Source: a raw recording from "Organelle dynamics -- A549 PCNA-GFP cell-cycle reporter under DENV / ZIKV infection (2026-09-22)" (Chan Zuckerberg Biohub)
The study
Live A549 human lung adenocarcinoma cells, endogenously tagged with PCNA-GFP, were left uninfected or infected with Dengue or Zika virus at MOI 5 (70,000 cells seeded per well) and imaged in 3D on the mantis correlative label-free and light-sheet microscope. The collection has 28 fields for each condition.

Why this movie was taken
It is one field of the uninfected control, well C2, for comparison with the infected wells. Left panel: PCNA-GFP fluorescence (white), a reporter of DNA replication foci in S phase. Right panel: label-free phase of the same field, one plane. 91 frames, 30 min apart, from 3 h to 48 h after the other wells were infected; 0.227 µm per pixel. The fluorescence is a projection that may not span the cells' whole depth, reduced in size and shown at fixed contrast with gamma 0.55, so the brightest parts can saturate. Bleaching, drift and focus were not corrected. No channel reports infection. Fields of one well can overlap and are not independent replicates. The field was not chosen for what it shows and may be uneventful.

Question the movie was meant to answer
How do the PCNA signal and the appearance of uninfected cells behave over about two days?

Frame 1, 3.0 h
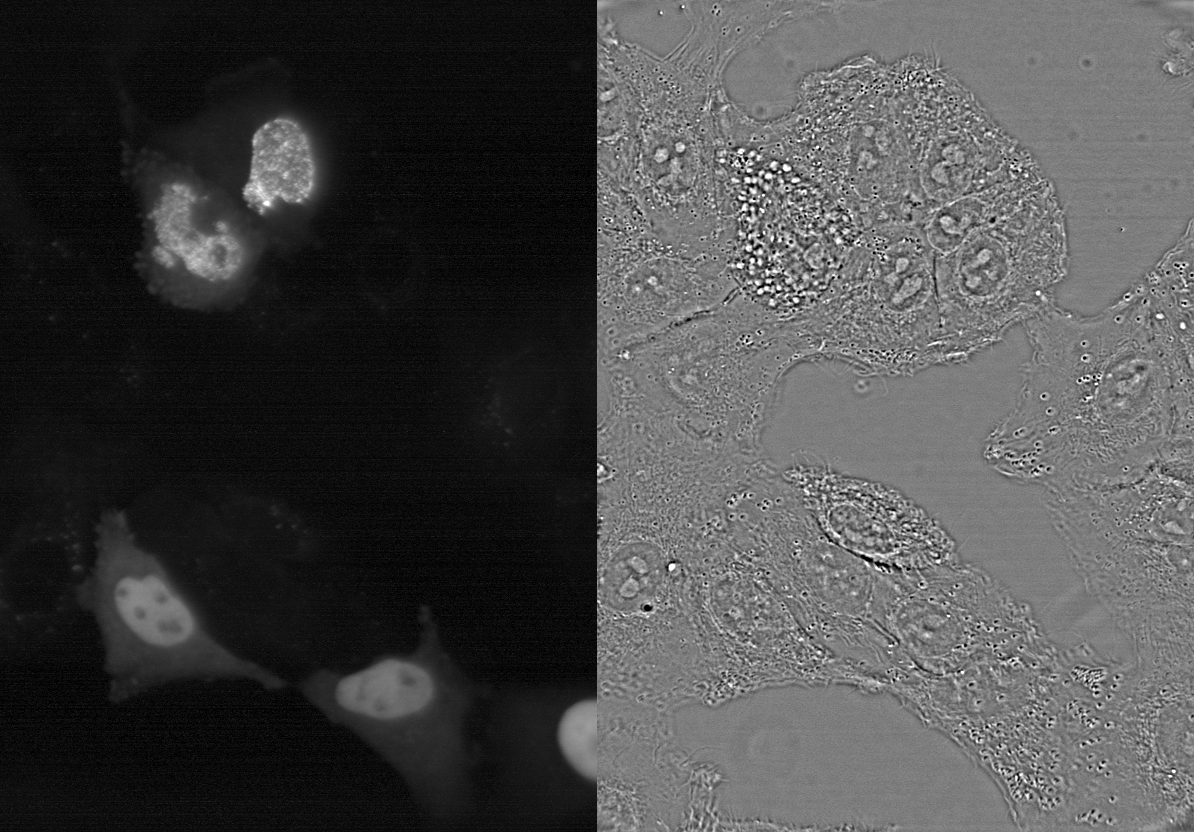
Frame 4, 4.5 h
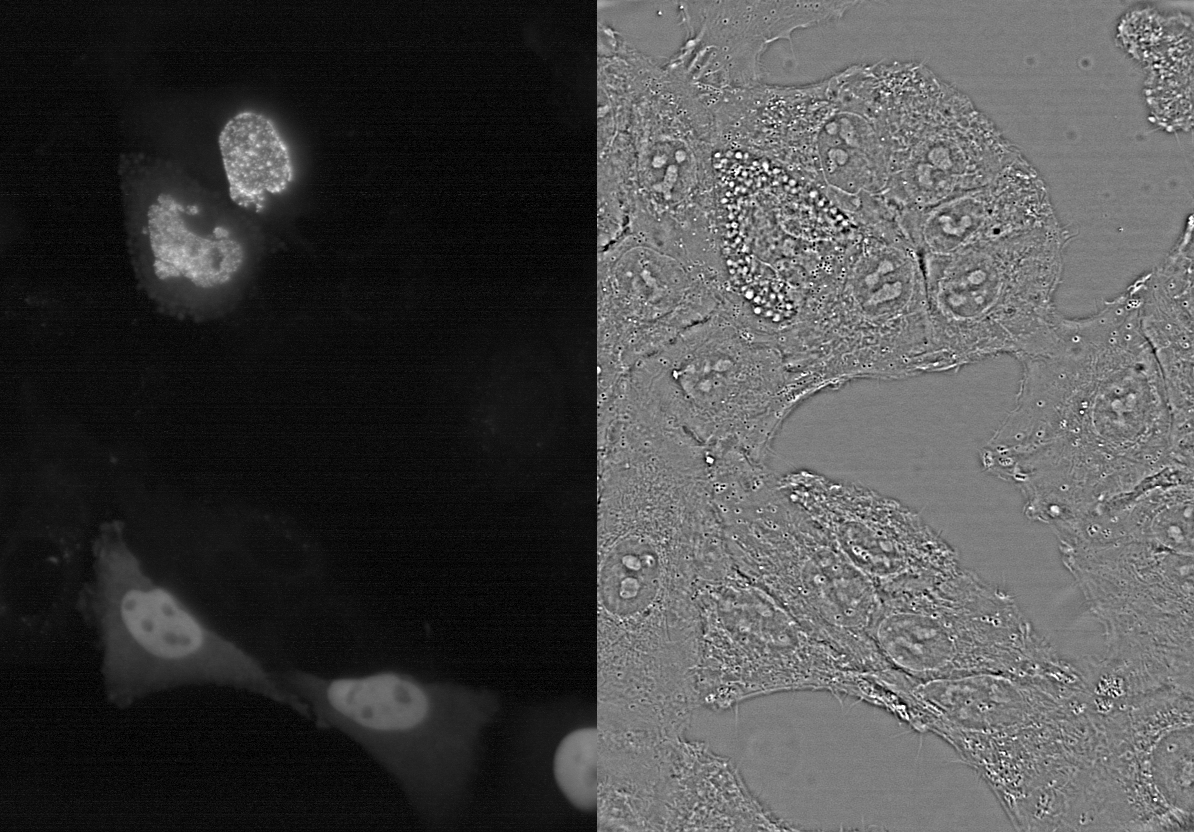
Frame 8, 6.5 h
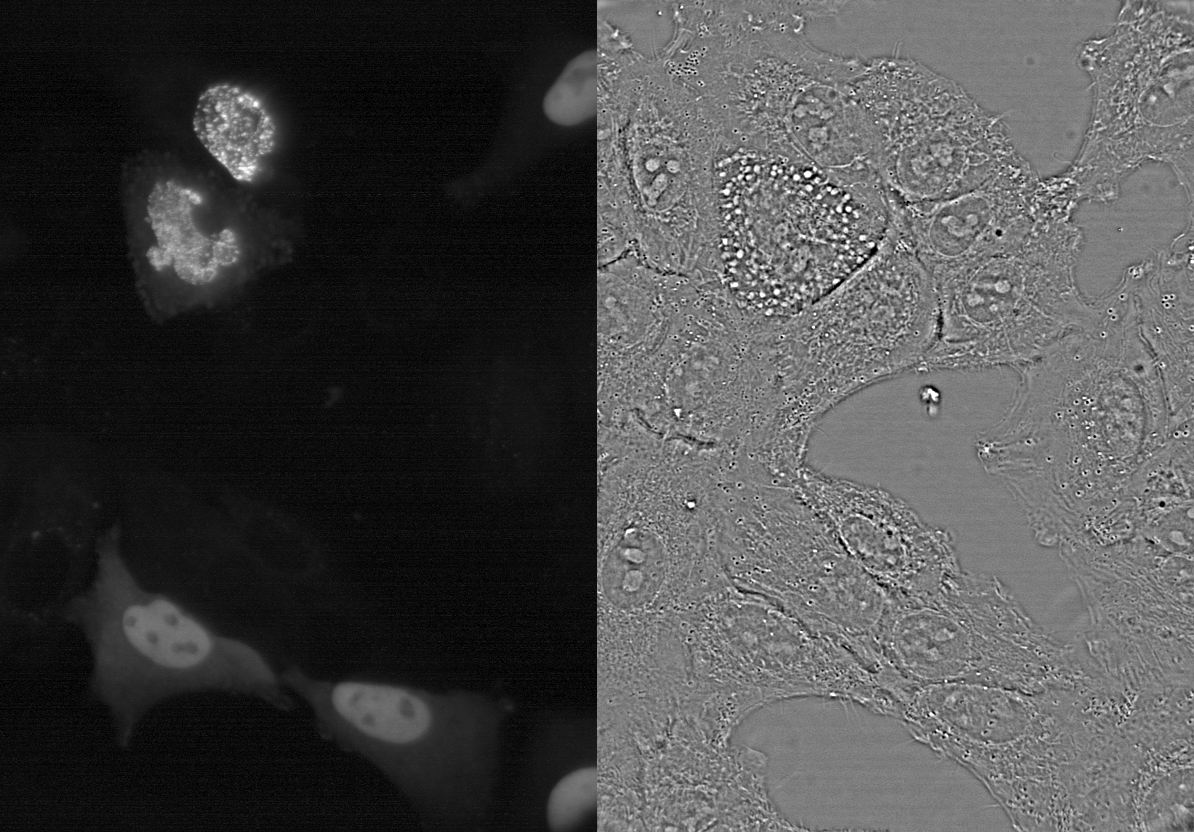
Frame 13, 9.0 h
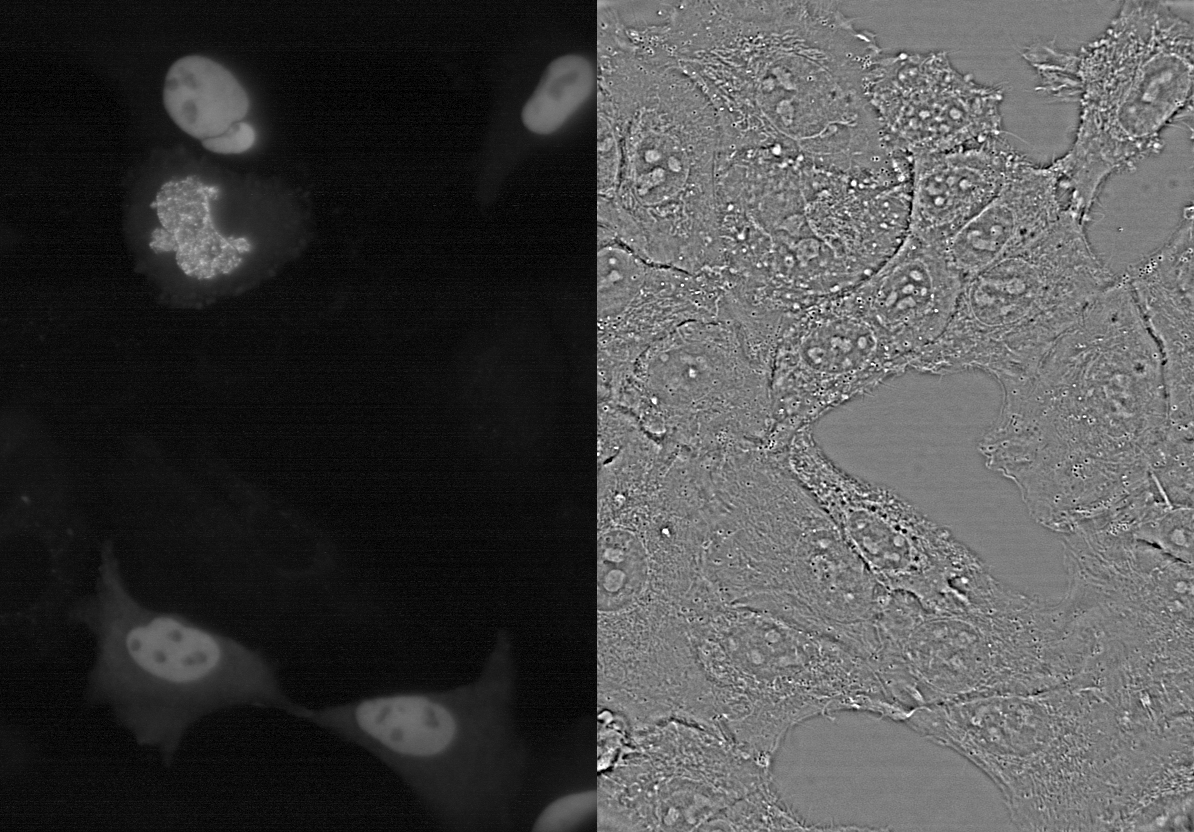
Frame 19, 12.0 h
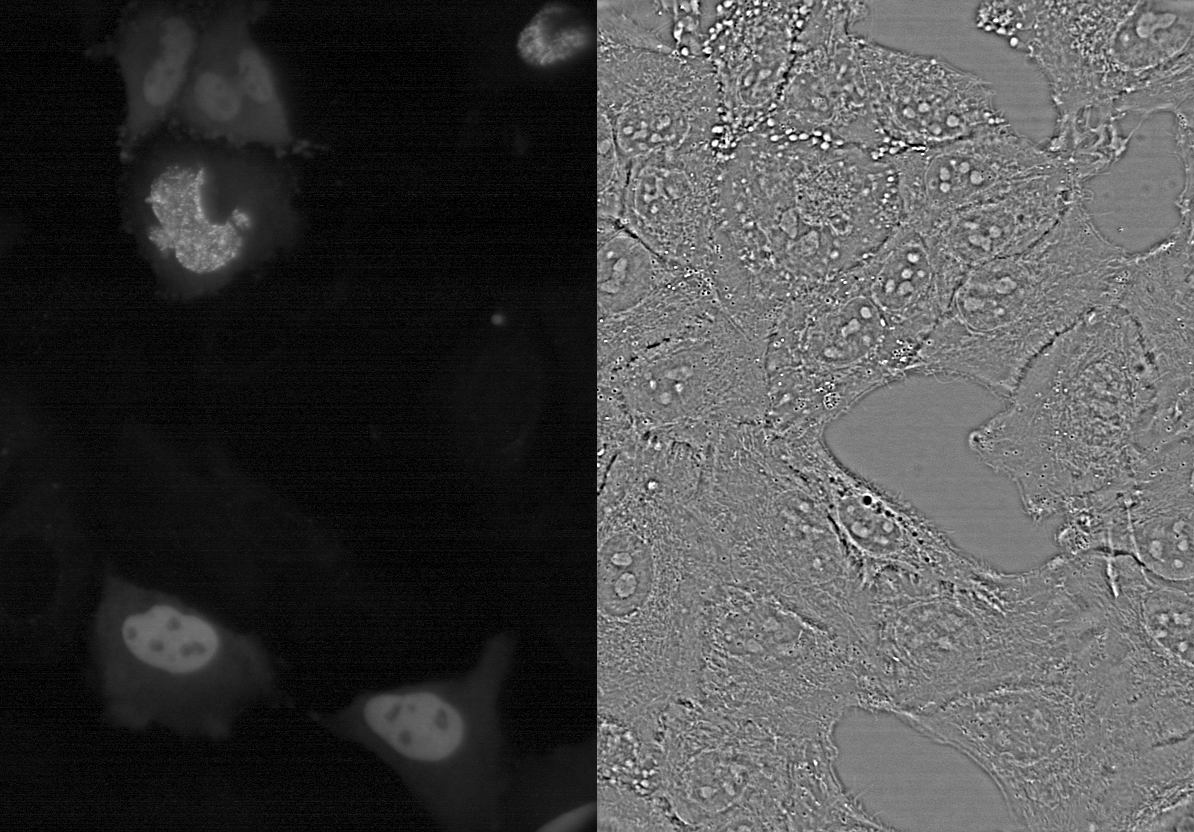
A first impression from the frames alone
The vesicle-filled cell keeps cytoplasmic PCNA throughout its long granular state, unlike cells in normal S phase. Seen: its nucleus is granular from 3.0 h to about 30 h, yet a halo of cytoplasmic PCNA-GFP is visible throughout, while the lower cells lose theirs in S. From about 26 to 33.5 h, as foci clear, the cytoplasm brightens, the body retracts onto a thin tether and small round bodies stand apart from the lobes; the cell is dying by 34.0 h. Inference: this argues against simply a slow S phase and fits PCNA held at damaged DNA, or a lobed nucleus with a leaky envelope. Rising cytoplasmic signal and retraction precede the collapse by roughly 7 h and could be an early warning of death without virus. The thicker, retracted body could produce part of the brightening.

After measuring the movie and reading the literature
One misshapen nucleus ended replication slowly, then died
In an uninfected culture, one lobed-nucleus cell kept some of the replication protein PCNA in its cytoplasm, lost its replication-like spots region by region over 5-7 hours (the other 24 of 25 automatically measured nuclei took an hour or less), and fell apart about 3 hours later.

Not tested: no EdU, damage, lamin or NLS marker, no volume, and no other dying cell was measured. This is one cell, so cause and early-warning value remain open.

PCNA clamps DNA during replication; its spots mark S phase. The first reader noted a cell with a notched nucleus, spotted for about 27 h, that keeps PCNA in its cytoplasm and dies without virus.

The halo is real, ending at the cell edge and several times brighter than scatter outside it. The contrast with normal S phase is only partly right. The two lower cells enter S with cytoplasm-to-nucleus ratios of 0.08-0.11 and fall to 0.005-0.023; the target stays mostly at 0.07-0.09. It resembles an early-S cell that does not advance, so the halo does not argue against a slow S phase.

The late brightening is modest: 11 units at 16 h, about 20 at 33 h, but 16 at 3 h. It partly follows the shrinking footprint (r -0.62), and a simple ring measure does not show it. Nuclear signal falls by 0.41M from 25 h while cytoplasm gains about 0.01M, which does not support leakage, though ruptures shorter than 30 min would be missed. The small bodies are present from frame 1. The cell is intact at 33.5 h and fragmented at 34.0 h.

A more distinctive feature is how the spots end. In 3 of 3 other cells here they vanish within 0.5 h, and 24 of 25 automatically found transitions over six movies took 0.5-1.0 h; most of these were not checked by eye. The target is the exception: its spots fade over 5-7 h, first from the lower lobe and upper tip, last at the neck. It is then smooth for 2.5-4 h and dies. That is no longer than a normal G2 here, so missing mitosis is not itself abnormal. Two other lobed nuclei cleared most spots abruptly, yet with 1-2 h regional differences: shape alone is not enough, and regional clearing may be a matter of degree.

The projection could contribute if a lobe left the imaged depth; crisp edges and a sharp nucleolar hole beside sharp spots make this unlikely, but whole-cell signal also fell by 20%, unexplained.

Best account, inferred: a damaged or mis-segregated cell in a prolonged, stressed S-like state. The nearest opened paper, PMC5464964, already reads S end from PCNA granularity; what remains is one instance of slow, regional spot loss before death. Searches were limited mostly to abstracts. EdU, gamma-H2AX, lamin or NLS reporters and more lobed cells would decide.

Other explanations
1. Leaky or briefly ruptured envelope (about 15%). FOR: lobed nucleus, satellites; nucleus loses 27% of signal from 25 to 33.5 h. AGAINST: no burst in half-hourly frames; nucleus stays about 10-22 times brighter than cytoplasm; over the same interval integrated cytoplasm gained only about 0.01M (up to 0.03M including satellites) against 0.41M lost. Ruptures shorter than 30 min would be missed.
2. Geometry as main cause of the late brightening (about 50%; compatible with the best reading). FOR: bright when compact at 3 h, dim when spread, r -0.62. AGAINST: area explains only about 40% of variance, and integrated cytoplasm rises after 16 h. Needs volume.
3. PCNA at damaged or stalled DNA rather than ongoing synthesis (about 20%; overlaps the best reading). FOR: duration, gradual loss. AGAINST: foci become coarser and sparser as in late S. Needs EdU and gamma-H2AX.
4. Large or polyploid genome with otherwise normal slow S (about 10%). AGAINST: nuclear area 6,000-7,000 px is close to neighbours at 5,000-6,500. Projected area does not measure DNA.
5. Projection or focus (about 10% for much of the regional effect). A thick retracted cell could carry a lobe partly out of the projected depth, blurring its foci. AGAINST: smooth areas keep crisp edges and a sharp nucleolar hole beside sharp foci; other nuclei stay sharp. Whole-cell signal loss is compatible with depth loss, bleaching or degradation and was not resolved.

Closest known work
Nearest opened: PMC5464964 (passages): endogenous mRuby-PCNA reads S end from granularity, and PCNA goes to the cytoplasm after envelope breakdown. Same: reporter and readout. Left as new: one lobed nucleus with slow regional spot loss before death.
PMC13761373 (opened, passages): NLS-GFP blebs and ruptures, repair usually in 10-15 min; lobulations described as not associated with rupture. Same: misshapen nuclei and leakage. Differs: no PCNA timing in those passages.
PMC3447815 (abstract only): live PCNA chromobody staging of S phase. Same: foci over time. Differs: no dying lobed cell in the abstract.
PMC4956615 (abstract only): PCNA retained on DNA into G2/M without Elg1. Same: delayed unloading. Differs: yeast mutant.
PMC7502055 (abstract only): long-term fate of micronucleated HeLa cells. Same: live fates. Differs: H2B-GFP, etoposide.
PMC3501000 (abstract only): cytosolic PCNA and neutrophil survival. Same: cytoplasmic PCNA. Differs: non-dividing cells, key regulator of survival.

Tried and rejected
A fixed 10-20 px ring mixes outside background in once the cell narrows and shows no late rise (16-23 falling to 13-18); a cell-outline mask was used instead, so the late rise depends on that choice, though it is visible by eye. The mask touches a neighbour near frames 19-25, inflating footprint and integrated signal there. Saturation and glare as the cause of the halo were rejected. Newly shed satellites were rejected. Lobed shape alone was not supported (2 of 2 others). The tracker's 28 h of S for this cell was dropped for about 27 h seen by eye, because it may count frames after death. Earlier statements of a 5 h smooth phase and a 0.03-0.05M cytoplasmic gain over the nuclear-loss interval were wrong and are corrected. The dengue movie was used only for S-exit timing; no claim about infection is made.

